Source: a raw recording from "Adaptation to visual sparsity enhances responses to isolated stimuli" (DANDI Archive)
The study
The authors image genetically targeted neurons of the optic lobe in living, head-fixed flies viewing light and dark patterns, and ask whether and how ON (brightening) and OFF (darkening) pathway neurons adapt to stimulus sparsity, that is, whether contrast changes are rare and isolated or dense.

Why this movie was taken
It is one of many recordings across cell types, collected to compare early visual neurons with downstream direction-selective ones. Here SPARC labelling puts the calcium indicator GCaMP6f (brighter = more calcium) in a subset of T4/T5 direction-selective neurons (R59E08 SPARC-I-GC6f; R42F06; nSyb-PhiC31) of a female, 2-7 days old. One optic-lobe plane. Top: fluorescence. Bottom: change from each pixel's clip median (grey none, white brighter, black dimmer). First minute of 17 min; 195 frames, each averaging 4 raw frames, about 0.31 s apart at the stated 13 frames/s (the file also carries a conflicting rate of 3). Stimuli and their times are not recorded; no scale. Background subtracted, smoothed, fixed contrast. Large alignment jumps were undone in 56 raw frames; remaining whole-image jumps are not neural. Speckle is photon noise; paired black and white edges may be motion, faint stripes stray stimulus light. The clip was not chosen for its content and may be uneventful.

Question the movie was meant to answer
Does calcium change in the labelled T4/T5 neurons during the visual stimulation session, and if so where, when and in which direction?

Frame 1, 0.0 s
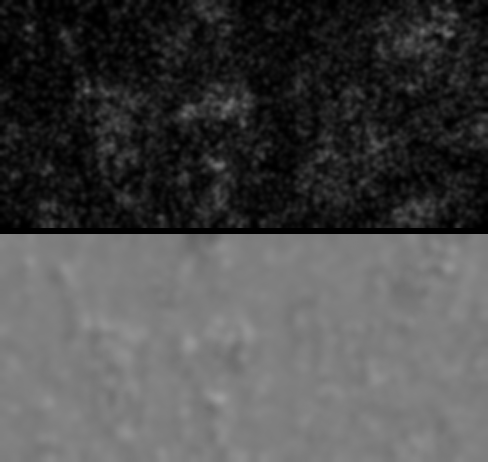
T4 and T5 neurons are the first strongly direction-selective cells in the fly's motion pathway, and a sparse subset of them carries GCaMP6f here. From other work, T4 dendrites in the medulla respond to moving bright edges and T5 dendrites in the lobula to moving dark edges. Each cell combines excitatory and inhibitory inputs from neighbouring points in visual space, so motion in its preferred direction depolarises it and opens voltage-gated calcium channels. Their axons sort into four lobula plate layers, one per cardinal direction. The experiment asks whether these responses adjust when contrast changes become rare or dense, and whether any adjustment is inherited from earlier neurons.

At the outset the labelled neurites look close to their usual calcium level for this minute. GCaMP6f is dim and patchy, strongest in a small central cluster and near one corner, probably bundled dendrites or axon terminals, although the plane does not show which neuropil this is. Baseline brightness also reflects how much indicator and membrane lie in focus, so brighter patches need not be more active. Departures from the median are weak and mix increases with decreases side by side, which fits slight tissue displacement and photon noise better than a coordinated response.

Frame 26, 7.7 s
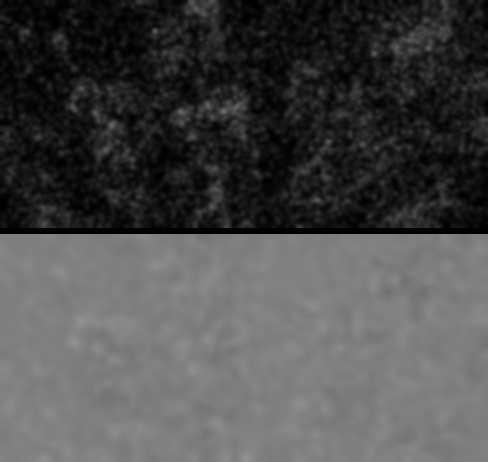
The labelled T4/T5 neurites hold a low, nearly steady calcium level through most of these eight seconds, after one brief rise at the very start. At 0.3 s a long, thin oblique neurite between the central cluster and the plane's far side brightens in GCaMP6f, peaks at 0.6 s well above the flicker and is back near baseline by about 1.5 s. The tissue barely moves meanwhile, so a short calcium entry in one cell is plausible, perhaps driven by the start of scanning or of the display, although a small depth shift could also reveal a thin process. From then on the central cluster and the patch near one corner keep their places and roughly their brightness.

Quiet is plausible for these cells: in other work, T4/T5 respond weakly to uniform or non-preferred input, because excitation and inhibition then fail to combine into strong depolarisation. Photon noise across the plane, which grows with stray light, also stays low and flat, so the screen was probably dark and unchanging. Sparse labelling and dim signal could still hide small transients.

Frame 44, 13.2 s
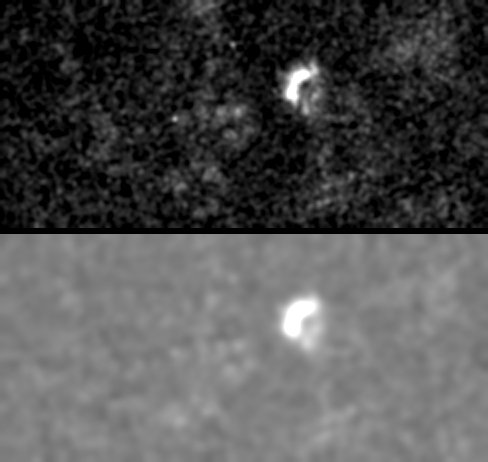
Many labelled T4/T5 neurites raise calcium in two waves, ending the quiet stretch as the screen probably brightens. Photon noise across the plane climbs steadily from 8.0 s to about 13 s, as growing stray light from a bright edge filling the display would cause. In the first wave (8.0 to 10.2 s) GCaMP6f brightens in neurites at several edges of the plane, part of the central cluster, the corner patch and a thin oblique neurite, and all are near baseline by 10.8 s. The second wave runs across the plane: a spot at one edge (11.1 to 11.4 s), a beaded neurite, then an arched and a curved one (12.0 s), swellings below the central cluster (12.3 to 12.6 s), and a curved arbor beyond it that is already bright at 12.9 s and by far the brightest now.

Strong depolarisation opening calcium channels, followed by clearance, would give such brief, local rises, and an edge crossing neighbouring receptive fields could recruit these cells in turn. Brightening would favour T4, which respond to moving bright edges. However, the tissue jumps at 12.3 to 12.9 s, so a depth change could have helped reveal the curved arbor.

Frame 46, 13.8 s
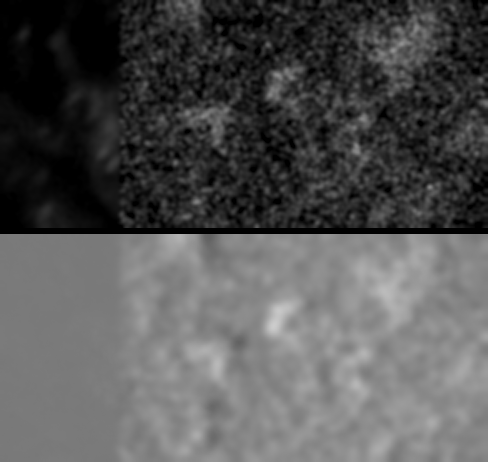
The curved arbor's calcium is probably falling, since its GCaMP6f brightness roughly halves with each sample, but the tissue moves during the same interval. The arbor drops and looks smeared at 13.5 s and remains as a fainter curve at 13.8 s. By then it and the central cluster have shifted together toward the same side, and the cluster shows paired increases and decreases, as displacement would produce. The blank strip is ground lost to realignment, not silenced neurites, and it also lifts the apparent brightness of the whole remaining plane, so the brighter corner patch is not new activity.

In a true fall, pumps and buffers clear calcium after the channels close, and GCaMP6f then releases it within a few hundred milliseconds (1 to 5 per second at 20 °C; PMC5138832), which suits the pace seen here. The arbor stays recognisable while it shifts, which also favours decay. A neurite leaving focus could look similar, and because the tissue jumped as the arbor appeared, depth remains a partial explanation.

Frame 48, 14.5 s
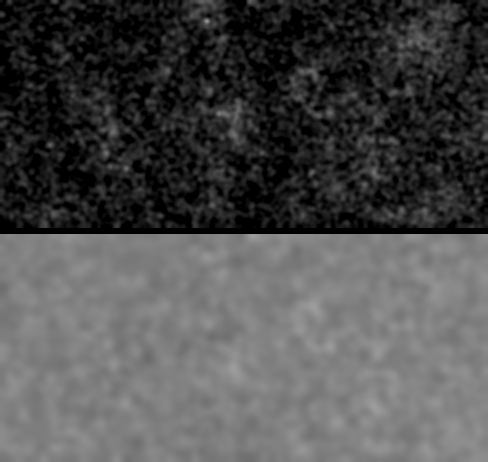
The curved arbor's calcium probably finishes clearing, and the labelled T4/T5 neurites are back near their usual low level as the tissue returns to its earlier position. The arbor is the small patch still visible beside the central cluster; it moves back together with the cluster, and its remaining GCaMP6f gain halves again by 14.2 s and is lost in the flicker by 14.5 s. Its decline is therefore smooth across about 1.3 s, through both the displacement and the return, as channel closure, extrusion and indicator unbinding would produce. A neurite leaving and re-entering focus should have recovered some brightness when the tissue came back, and it does not.

The slight dimming of the rest of the plane is uniform, including ground without neurites, because the background correction returns to normal with the blank strip gone. It is neither a calcium fall nor evidence of a depth change. The cluster's paired increases and decreases blur at 14.2 s and have almost gone by 14.5 s, so they were displacement. No new response is clear.

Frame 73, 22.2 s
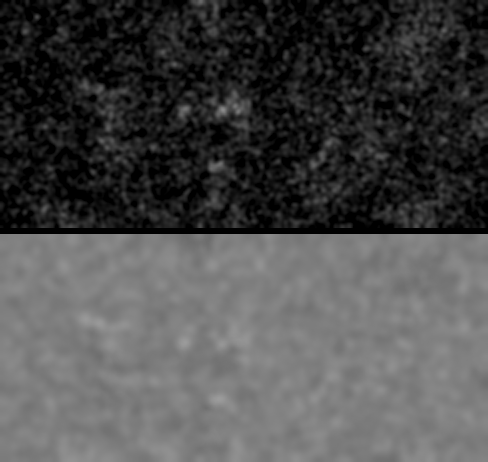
The labelled T4/T5 neurites stay near their low baseline calcium for these eight seconds, and the curved arbor that flashed at 13.2 s does not flash again. Photon noise meanwhile stays on the high plateau it reached at about 13 s, so the screen was probably bright and unchanging. Quiet under steady light fits cells that report moving contrast rather than brightness itself: without a passing edge, excitation and inhibition do not combine into strong depolarisation and the calcium channels stay mostly closed. The higher noise would, however, hide weak responses.

At 22.2 s a few separate spots rise slightly in GCaMP6f: parts of the central cluster, a spot on either side of it and a short oblique neurite farther out, while the corner patch does not. Such selectivity would fit weak calcium entry in a few cells or branches. But these spots barely exceed the flicker, and the cluster's rise borders a slight decrease, so a small shift or focus change could explain it. A sharper dip of the cluster at 17.2 s lasts one sample and is displacement. The noise begins to ease at 22.2 s, so darkening may be starting.

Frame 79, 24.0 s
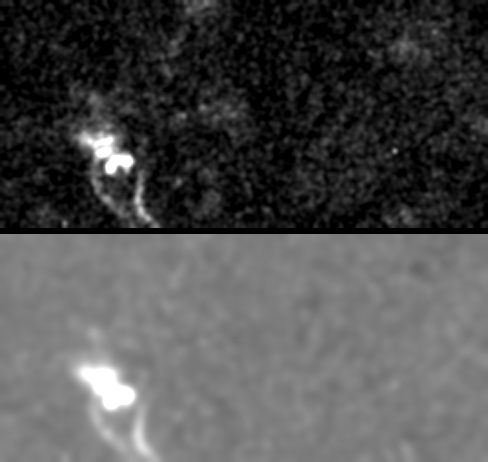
One or a few labelled T4/T5 neurons probably undergo a strong calcium rise as the screen darkens. Photon noise across the plane has been falling since about 22 s, as shrinking stray light would cause, so T5, which respond to moving dark edges, are likelier sources than T4. The faint spots at 22.2 s fade by 23.1 s, so they were not the onset. At 23.7 s a branched arbor appears where almost nothing was visible at 23.4 s, with one thin neurite bright along its length. By 24.0 s its compact swellings are far brighter, a second neurite has brightened and the first has dimmed.

Depolarisation opening voltage-gated channels could raise calcium this fast, and the swellings may be terminals, where such entry would promote transmitter release. The unequal neurites could belong to two cells recruited in turn, or one may be leaving focus as the other enters.

The central cluster stays nearly in place and the remaining field hardly changes, which favours calcium over bulk movement, although a local depth shift remains possible. The edge's direction is unknown, so direction selectivity cannot be tested.

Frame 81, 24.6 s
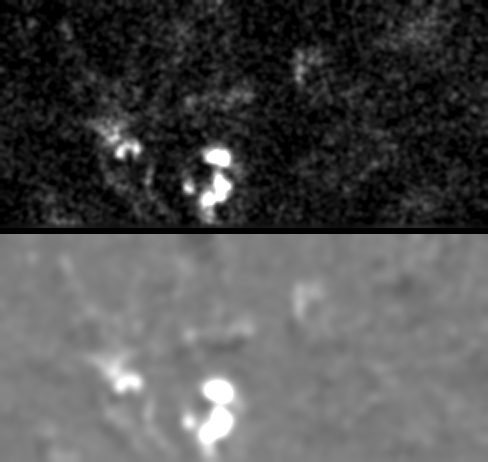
A second group of labelled T4/T5 swellings probably undergoes a strong calcium rise while the first arbor's calcium is falling. Where only a faint curved trace was present at 24.3 s, several compact swellings beside the first arbor are intensely bright at 24.6 s. The first arbor loses about half or more of its GCaMP6f gain by 24.3 s and its neurites fade, but its swellings keep their shape and stay above baseline. That fits closing calcium channels followed by clearance and indicator unbinding.

An edge crossing neighbouring receptive fields could recruit cells in this order, since T4/T5 are retinotopic, but two unrelated responses would look similar.

The tissue also shifts by 24.6 s: the first arbor and central cluster move the same way, and the cluster's paired increase and decrease are displacement. A depth change could therefore have helped reveal the second group. A weaker rise in a patch farther away has no dark partner, and once the shift is allowed for it lies where the curved arbor flashed at 13.2 s. The tissue was then displaced the other way, so this weak return favours calcium in that arbor over a chance of focus.

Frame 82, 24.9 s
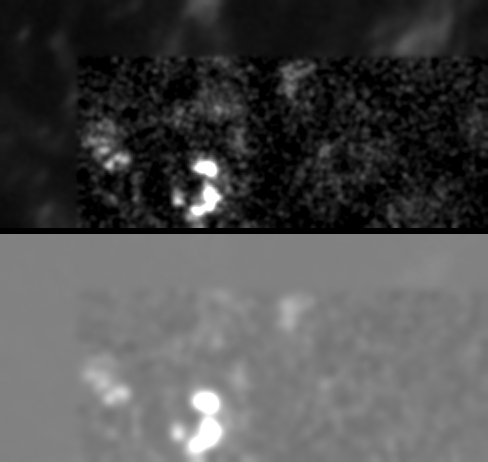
The second group of T4/T5 swellings keeps its calcium high while the first arbor's calcium keeps falling, so the two are at different phases of their responses. The second group's swellings stay intensely bright and keep nearly the same arrangement, although the small swelling beside them dims. The first arbor's paired swellings lose more GCaMP6f brightness, as expected if its channels have closed and calcium is being cleared. In the second group, channels are probably still open or have closed too recently for indicator and buffers to have released their calcium. Because the brightest swellings saturate the display, a small rise or fall there would be hidden.

Both groups and the weaker distant patch shift together by a similar distance, so this displacement is bulk movement. The second group staying bright through it makes a brief sweep through focus less likely. However, the central cluster has become more diffuse, so depth may also have changed and could contribute to the first arbor's dimming. The blank margins are ground lost to realignment, not silenced cells.

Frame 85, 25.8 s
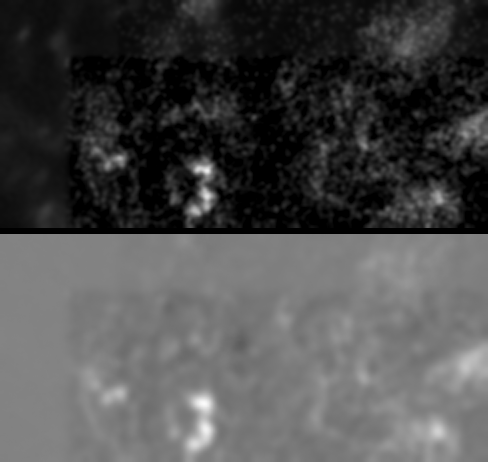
The second group of T4/T5 swellings is now probably clearing its calcium while activity appears farther across the plane. Its GCaMP6f brightness falls steadily from 25.2 s without the swellings changing arrangement, and they barely move until 25.5 s. That fits channel closure followed by calcium extrusion and indicator unbinding better than sideways displacement. The first arbor's swellings fade more slowly, still above baseline.

Beyond them, a thin branched neurite brightens at 25.2 s and is nearly gone by 25.8 s. A diffuse patch farther along rises at 25.2 s and stays raised, and another beyond it, at the field's edge, strengthens from 25.5 to 25.8 s. From the first arbor at 23.7 s onward, the onsets now run broadly in one direction. A moving edge recruiting retinotopic neighbours would probably do this, although stimulus timing and cell identities are unknown.

Tissue shifts again at 25.8 s, so the final patch brightening is less secure; the brighter margins reflect realignment, not recruitment.

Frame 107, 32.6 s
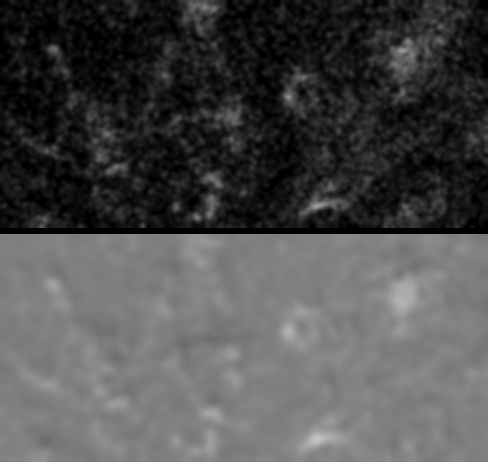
The T4/T5 activity that swept the plane from 23.7 s ends, and calcium in most responding neurites returns close to baseline as the screen probably becomes dark and steady. Photon noise reaches its floor by about 27 s. The second group's GCaMP6f falls steeply by 27.1 s, and the first arbor and both distant patches fade over a similar period, as expected when depolarisation stops and pumps clear calcium. The second group's swellings then stay faintly above their level in the opening seconds until 32.6 s, with small upturns at 28.6 and 30.5 s. GCaMP6f releases calcium too quickly to explain seconds of residue (PMC5138832), so weak continuing calcium entry or an altered focal depth is more likely.

At 32.6 s, just as the noise starts to climb again, different neurites begin a weaker rise: a ring-shaped arbor beyond the central cluster, at the place of the curved arbor that flashed at 13.2 s, a curved oblique neurite past the second group, and a compact part of the corner patch. The same oblique neurite and corner patch rose as the noise first climbed near 9 s, so a second brightening of the screen is probably recruiting the same cells. Thin neurites beyond the first arbor also emerge, so a depth shift could contribute.

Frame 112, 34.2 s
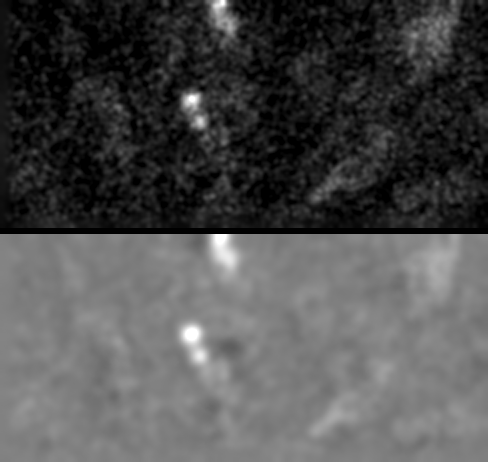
Calcium probably rises briefly in several different T4/T5 neurites in turn as photon noise climbs, which suggests a screen still filling with light. The ring-shaped arbor's weak rise becomes strong along one arc at 33.2 s, in the same place and shape as the curved arbor's flash at 13.2 s, then falls sharply by 33.5 s and is almost gone by 33.8 s. A repeat this exact, during the same phase of brightening, makes brief channel opening and clearance likelier than a chance sweep through focus. At 33.5 to 33.8 s the oblique neurite widens into a bright, fan-like branch and the corner patch rises with it, as both did more weakly near 9 s; the branch dims by 34.2 s. Its altered outline allows some focus change.

At 34.2 s two compact swellings beside the central cluster and a neurite at the plane's edge become intensely bright within one sample, perhaps through calcium entry in one or more cells. The tissue jumps in the same sample, carrying the cluster and corner patch the same way and leaving part of the cluster's old place below its median. Displacement alone adds no brightness, but a depth change could help reveal the swellings. Whether they decay in place will be informative.

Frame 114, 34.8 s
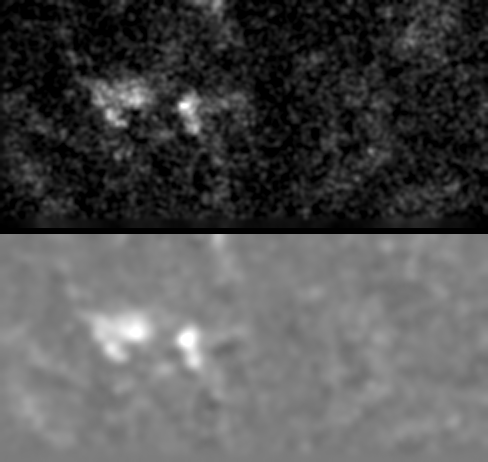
Calcium probably peaks in the two T4/T5 swellings beside the central cluster and starts to fall as another arbor becomes active. From 34.2 to 34.5 s the swellings brighten strongly with little further movement, enough to saturate the display, and a fainter extension brightens next to them. Calcium entry continuing through open channels explains this growth better than sideways displacement. By 34.8 s roughly half of the GCaMP6f gain has gone, and both swellings remain bright and recognisable. Channel closure and clearance could do this, although they also shift slightly, so a depth change may steepen the fall.

The edge neurite is already fading by 34.5 s and is faint by 34.8 s, so it peaked earlier and may belong to another cell.

At 34.8 s a broad, lumpy arbor lights up beyond the swellings, away from the central cluster, where only a faint trace was visible. It lacks a dark partner, so calcium entry in a neighbouring cell is plausible. A moving edge could recruit the cells in this order, but arrival in focus remains possible until the arbor's later time course is seen.

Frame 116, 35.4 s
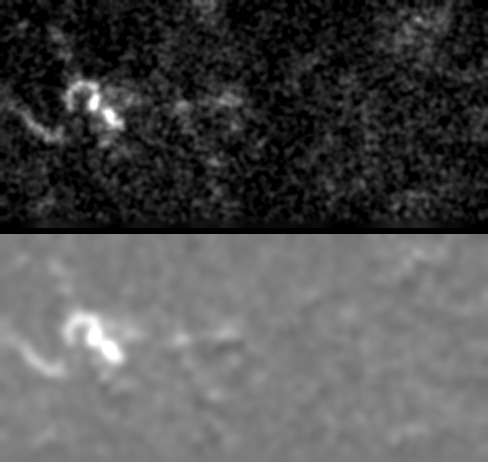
Calcium probably surges in a chain of T4/T5 swellings within the lumpy arbor, then begins to fall, while activity extends farther from the central cluster. At 35.1 s these swellings saturate the display, but by 35.4 s they have shrunk to two bright cores. The rest of the arbor, already bright at 34.8 s, fades. Its parts therefore follow different time courses, suggesting overlapping neurites of more than one cell or unequal calcium entry within one.

A thin curved neurite farther out appears at 35.1 s and is still bright at 35.4 s, while the two swellings beside the cluster fade toward baseline. An arched neurite joined to the chain becomes more sharply outlined. This arch and curved neurite lit together, more weakly, at 12.0 s, so the same cells are probably answering a second brightening of the screen.

From the curved arbor at 33.2 s onward, the sequence now runs opposite to that of 11.1 to 13.2 s, as an edge moving the other way across retinotopic neighbours would produce. A stronger response to one direction would fit direction-selective cells, but the edge's course is unknown. The chain stays nearly in place without a dark partner, which argues against sideways displacement, although a small depth change may contribute.

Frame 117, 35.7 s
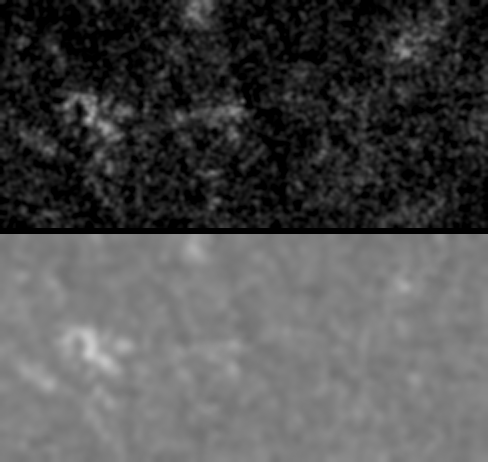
Calcium in the lumpy arbor and the curved neurite beyond it probably falls steeply, but the tissue moves during the same sample and may exaggerate the drop. The two bright swellings and the arched neurite lose most of their GCaMP6f brightness within about 0.3 s, yet keep their arrangement and stay above their median. The curved neurite dims with them to a faint, beaded trace. Channel closure followed by clearance and indicator unbinding could begin such a fall, although its near-simultaneity in both structures also suits a change of focus or motion blur.

The arbor, central cluster and corner patch all shift the same way, and the cluster's paired increase and decrease largely disappears, so the tissue is probably returning toward its usual position. Since the cluster and corner patch do not dim comparably, the loss is selective, which favours some real calcium decline. A patch at the plane's edge brightens as the tissue moves, probably by entering view. No clear new recruitment extends the outward progression.

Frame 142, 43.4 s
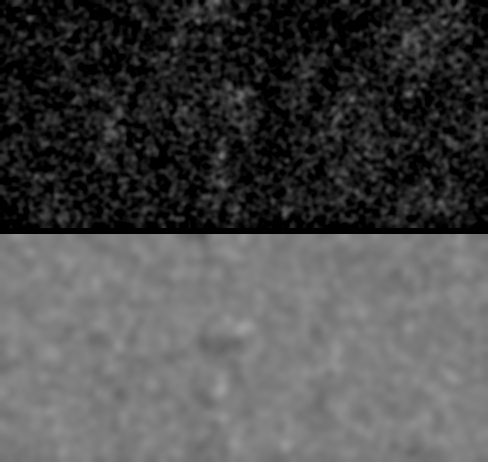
The labelled T4/T5 neurites return to low, quiet calcium after this burst of activity. The lumpy arbor and the curved neurite beyond it lose their remaining GCaMP6f gain by 36.9 s and do not brighten again. With no further calcium entry, extrusion and indicator unbinding would finish such a decline within about a second. A dim band stays where the arbor was, probably resting indicator in its own or overlapping neurites. Unlike the second group after 27 s, this arbor leaves no lasting residue.

The plane-edge patch stays raised at 36.9 s while the central cluster also sits slightly displaced, and both are near baseline by 38.2 s. At 43.4 s the cluster moves the opposite way, with paired increase and decrease, while the edge patch dips. This supports tissue movement as the main cause of the patch's changes.

Photon noise finishes climbing at about 37.5 s and then stays high, as after 13 s, so the screen was probably bright and steady. The neurites again fall silent under steady light, which fits activity tied to changing contrast rather than to brightness, although the raised noise would hide weak responses.

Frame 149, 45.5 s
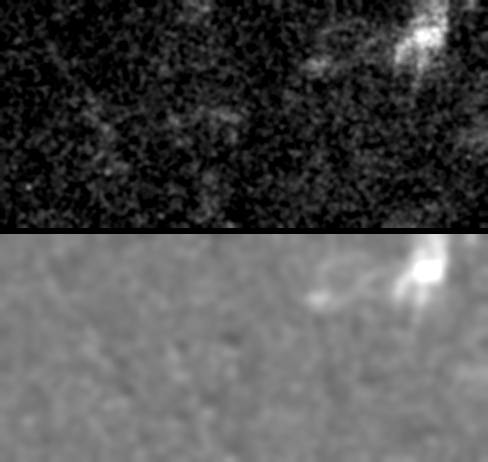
Calcium probably surges in a branched T4/T5 arbor at the corner patch, ending the quiet stretch. The neurites stay near baseline through 44.9 s, and the central cluster's displacement has largely gone by 44.0 s. At 45.2 s, small swellings between the cluster and the corner brighten modestly. By 45.5 s the nearest of these to the corner has dimmed, another persists beside a faint looped neurite, and the corner arbor has gone from near its median to saturating GCaMP6f brightness, strongest in a compact core with several processes.

Strong depolarisation opening calcium channels could do this within one sample. The order, swellings first and corner arbor next, would suit a moving edge recruiting retinotopic neighbours, but two points and an unknown stimulus cannot establish that.

The arbor has no dark partner and most of the plane hardly changes, which argues against sideways movement. The central cluster is slightly altered, so a depth shift may contribute; decay in place would favour calcium.

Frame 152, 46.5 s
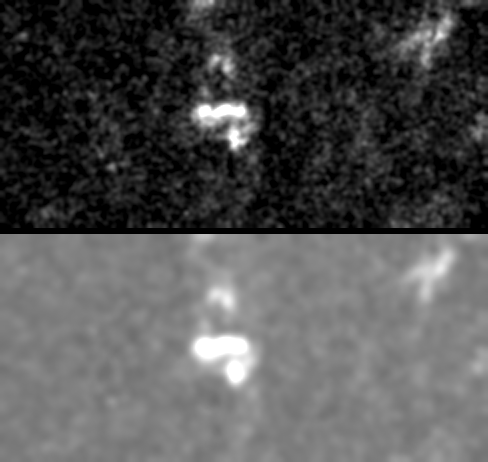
The central cluster of T4/T5 neurites probably undergoes its first strong calcium surge of this minute, while the corner arbor's calcium clears. The corner arbor peaks at 45.8 s, when a patch at the plane's edge just beyond it also brightens. The arbor weakens at 46.2 s and has lost about two thirds of its GCaMP6f gain by 46.5 s, still in place with its branches recognisable. That is the decay expected after channel closure, and it supports reading its flash as calcium.

The cluster is only faint and diffuse at 46.2 s. By 46.5 s a row of swellings and a compact one next to it saturate GCaMP6f, and a small arched neurite nearby rises more weakly. Because these swellings lie where the cluster was already visible at rest, and have no dark partner, calcium entry explains the surge better than new neurites arriving, although the blur at 46.2 s allows some focus change.

Activity has gone from between cluster and corner, to the corner and the edge beyond it, then back to the cluster, so a single edge sweeping one way, as suggested at 45.5 s, now looks less likely. Cells with different preferred directions or separate stimuli could produce this order.

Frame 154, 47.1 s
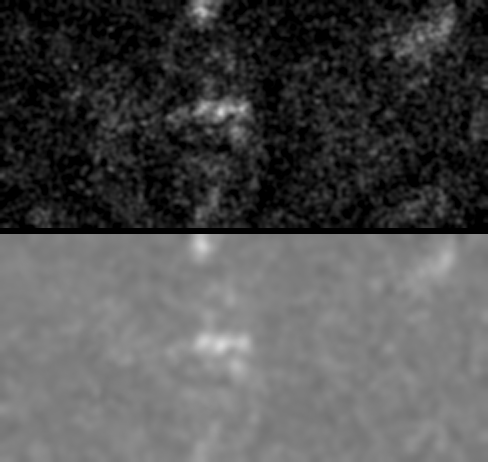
Calcium in the central cluster of T4/T5 neurites probably clears within about 0.6 s of its surge, which strengthens the reading of that surge as a brief response. Its row of swellings falls from saturating GCaMP6f brightness to two bright cores by 46.8 s, then to a modest rise above median by 47.1 s. The compact swelling next to the row dims faster, so it may belong to another cell or have stopped admitting calcium sooner. The structures stay in place without dark partners, as channel closure, extrusion and indicator unbinding would produce. The arched neurite and corner arbor fade too, but the corner arbor also loses its sharp branches, so a small focus change may steepen the declines.

At the plane's edge, beyond the arched neurite, an oblique neurite peaks at 46.8 s and is weaker and more diffuse by 47.1 s. This later peak could be another cell recruited in turn, but a process at the border could also have moved into view. Faint traces elsewhere barely exceed the flicker.

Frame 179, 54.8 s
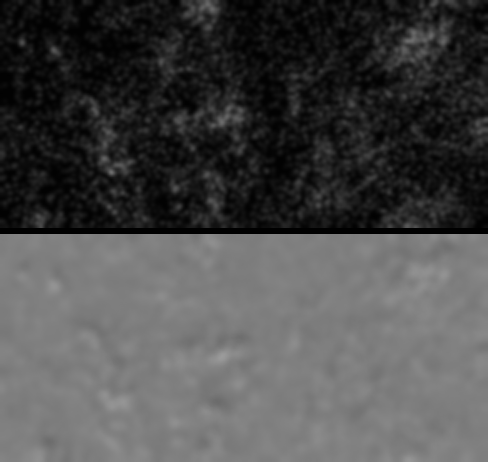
Calcium probably surges in one more T4/T5 process before the labelled neurites settle. At 47.4 s, one sample after the cluster's fall, a beaded neurite running from the cluster away from the corner becomes intensely bright, saturating GCaMP6f at its swellings. It loses more than half of its gain by 47.7 s and remains as a thin trace with the cluster until about 50 s. No dark partner accompanies it, so brief channel opening and clearance explain it best, and it extends the recent activity away from the corner.

The corner arbor then surges a second time: it brightens abruptly at 49.8 s, peaks by 50.2 s at nearly half the strength of its 45.8 s response and is close to baseline by 52.3 s. Faint rises at the plane's edge and in the second group's swellings near 49 s are weaker and could include a focus change.

Photon noise falls from 46.8 s to its floor at about 51.7 s, so these responses probably accompany a screen going dark, as the burst from 23.7 s did, and would favour T5. Once it is dark and steady the plane stays near baseline. The cluster's faint paired increase and decrease at 54.8 s is displacement, not renewed activity.

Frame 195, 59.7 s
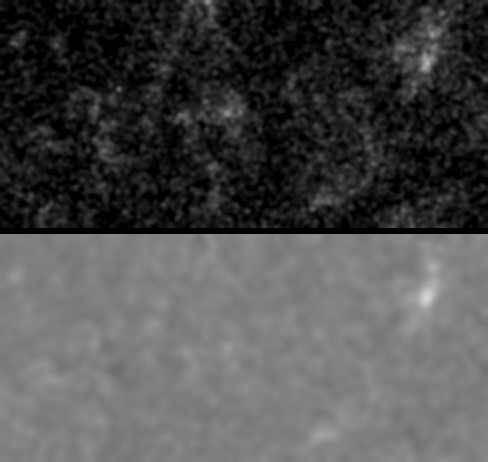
Another burst of calcium probably recruits the T4/T5 corner arbor, then the central cluster and the oblique neurite near the plane's edge, as photon noise climbs again and the screen presumably brightens. The neurites stay near baseline through 56.3 s. At 56.9 s the arched neurite that lit at 12.0 and 35.4 s rises faintly. A compact part of the corner arbor brightens sharply at 57.2 s and peaks at 57.8 s, then dims while a neighbouring part grows, peaks at 59.1 s and persists to 59.7 s, suggesting two cells or branches responding in turn. The cluster rises at 57.5 s, peaks at 57.8 s and is nearly at baseline by 59.7 s. The oblique neurite rises from 57.5 s, is brightest at 58.8 to 59.1 s and then fades, although its changing outline allows some focus shift.

Noise has now begun to climb at about 8, 32.3 and 57 s and to fall at about 22 and 47 s, a cycle near 24.5 s. The corner patch, oblique neurite and arch rise in all three brightenings, which makes visual drive much likelier than chance movement and suggests some are T4. Adaptation and direction selectivity still cannot be tested without the stimulus record.

